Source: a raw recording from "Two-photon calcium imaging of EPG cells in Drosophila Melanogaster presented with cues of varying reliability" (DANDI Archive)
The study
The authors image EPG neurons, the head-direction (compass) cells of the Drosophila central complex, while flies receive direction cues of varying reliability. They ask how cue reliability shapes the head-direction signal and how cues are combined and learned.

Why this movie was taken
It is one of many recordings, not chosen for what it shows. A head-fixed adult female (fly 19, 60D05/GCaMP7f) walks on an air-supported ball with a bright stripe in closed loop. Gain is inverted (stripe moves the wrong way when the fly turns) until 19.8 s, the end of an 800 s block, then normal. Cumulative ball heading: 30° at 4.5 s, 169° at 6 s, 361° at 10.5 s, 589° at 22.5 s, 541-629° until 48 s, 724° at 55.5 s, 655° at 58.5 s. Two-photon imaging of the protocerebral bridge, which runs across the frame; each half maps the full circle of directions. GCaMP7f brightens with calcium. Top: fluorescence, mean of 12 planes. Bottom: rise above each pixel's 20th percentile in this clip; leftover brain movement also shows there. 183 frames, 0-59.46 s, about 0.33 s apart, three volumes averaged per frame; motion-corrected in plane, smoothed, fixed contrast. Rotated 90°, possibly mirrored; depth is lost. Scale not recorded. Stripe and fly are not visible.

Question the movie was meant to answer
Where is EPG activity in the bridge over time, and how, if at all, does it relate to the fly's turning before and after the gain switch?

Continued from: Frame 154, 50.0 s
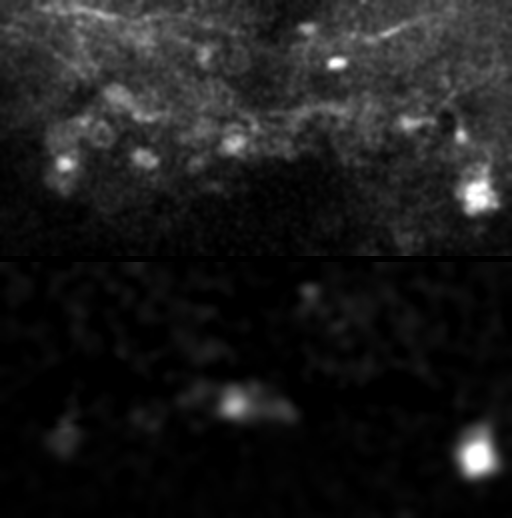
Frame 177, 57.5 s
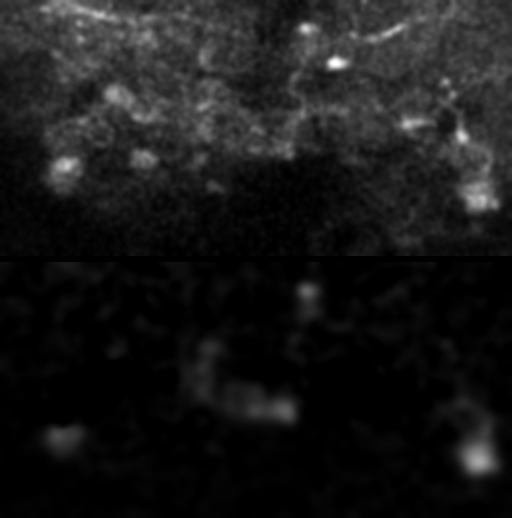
The compass keeps moving opposite to its early relationship with the ball, strengthening the case that the stripe set its direction during inversion. After slipping partly forward by 51.3 s, the EPG bump returns by 52.6 s and shifts further backward, with a brief forward flick at 53.9 s. It is furthest back and strong near 55.5 s. By 57.5 s it has weakened and swung forward by about one glomerulus, to the innermost glomeruli of one half, while the other half's far outer end relights.

Ball heading rises from 651° to 724° between 49.5 and 55.5 s as the bump moves net backward, then falls 65° by 57 s, just when the bump swings forward. Under inverted gain, rising heading accompanied forward rotation. Plastic ring-neuron input therefore probably dominated PEN input then; now both should agree. Sparse ball timing and the seam crossing keep any single shift tentative, but turns in both directions now fit.

The dimming fits slower turning after the turn ends. An isolated spot above the bridge brightens as the bump nears the seam; it has done so at earlier seam visits too, following the innermost glomeruli with a slight lag. It is probably the cell body of an EPG tuned to that direction, rather than a sign of depth movement.

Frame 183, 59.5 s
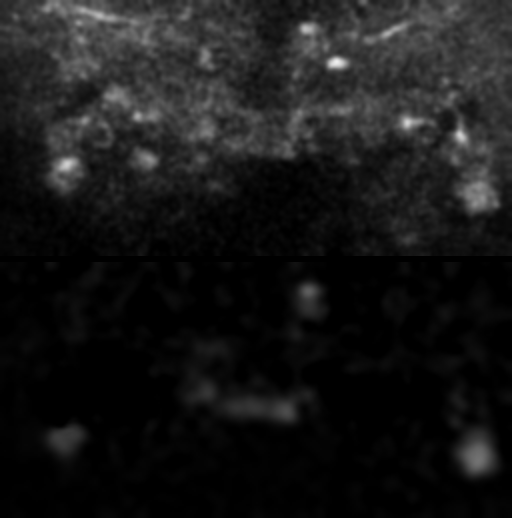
The compass holds its direction at the seam while its activity ebbs. From 57.5 to 59.5 s EPG calcium stays at the outer end of one half, and in the other half at the innermost glomeruli and, weakly, the far outer end, so the forward swing has stopped. The outer peak dims gradually to about 59.1 s and recovers slightly, while the inner glomeruli fade into an even, dim chain.

The fly has stopped turning too: ball heading is 659° at 57 s and 655° at 58.5 s. A still bump during a still ball fits a compass tied to the fly's turning and to the stripe, and the loss of turning-related excitation probably explains the dimming, leaving recurrent excitation and the still stripe to hold the bump, as in the quiet period before 35.3 s. The isolated spot above the bridge stays lit, as expected if it is the cell body of an EPG tuned to this direction. The compact steady spot dims by about 15% to 59.1 s, so a small shift in depth may add to the fading.

The opposite pairing of ball and bump before and after the switch favours stripe control of direction during inversion, although the slip from 18.6 s and several swings larger than the ball's net movement show that the bump does not follow any single cue exactly.

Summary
EPG neurons represent heading as one activity bump in the ellipsoid body, seen as two copies in the bridge. Known recurrent excitation and broad inhibition keep it compact; PEN neurons and plastic visual ring-neuron inputs can move it. Here the paired copies shifted the same way throughout, usually between neighbouring glomeruli. "Forward" below means toward the midline in one half and outward in the other.

During inversion, EPG activity surged at a fast turn and the bump rotated forward about 260° from 4.6 to 11.1 s, broadening at 8.2 and 10.1 s. It completed the circle by 13.1 s, held from 14.0 to 17.3 s while the fly hardly turned, and surged forward at 18.0 s. From 18.6 s it slipped back about one glomerulus, shortly before the 19.8 s gain switch.

Under normal gain the bump did not jump at the switch. It drifted backward to 22.5 s, swung to and fro, nearly fell silent around 34 s while the fly stood still, surged forward at 38.2 s, and shifted two to three glomeruli backward across the seam by 50.0 s. It was furthest back near 55.5 s, then swung forward and weakened, ending at the seam.

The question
The movie shows clearly where the activity was, and its relation to turning flips sign at about the gain switch. Under inverted gain the bump moved forward as ball heading rose: about 355° for 379° of ball rotation from 4.5 to 13.5 s, and about 168° for 147° from 10.5 to 19.5 s. Under normal gain it moved backward as heading rose (for example 19.5-22.5, 27-28.5, 39-40.5 and 48-49.5 s) and forward as heading fell (37.5-39 and 55.5-57 s). Every 1.5 s interval with at least 25° of turning fits: seven with the same sign before the switch, eight with opposite sign after (correlation about +0.55 before, -0.81 after). Five other flies also show the normal-gain sign; one recorded late in an inversion block shows the flipped sign, while those just entering inversion show no clear relation.

Self-motion alone predicts no flip, so the stripe probably set the bump's direction late in inversion. The evidence is correlational: ball readings are sparse, the stripe is not visible, the pre-switch slip blurs the moment of change, and the bump sometimes moved without the ball. Relearning is not tested.

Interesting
1. The bump broadened and EPGs behind it brightened at 8.2 and 10.1 s, while summed calcium did not fall and the fly was turning at 50-55° per second. This could be a transient loss of inhibitory balance under conflicting cues. Confidence is high that it broadened, low for conflict. Compare bump width with moment-by-moment turning under both gains and in darkness.

2. Activity nearly vanished around 34 s, then partly recovered near the same site by 35.3 s, while the ball turned only about 3°. Turning-related drive had probably gone; weak recurrent activity or the visible stripe may hold the direction. Confidence is high in the dimming, of which depth movement explains only a small part, and low in what preserves the site. Remove the stripe during standing and test whether the site persists.

3. The sign flip seems rapid, within seconds of the switch, whereas flies just entering inversion show no clear relation of bump to ball. Flies may learn to trust the stripe over self-motion during a long inversion. Confidence is high in the flip in this fly, low in learning, which rests on comparing different flies. Follow the bump-to-ball relation through a whole inversion block in single flies, with full stripe traces, and silence PEN or ring neurons.

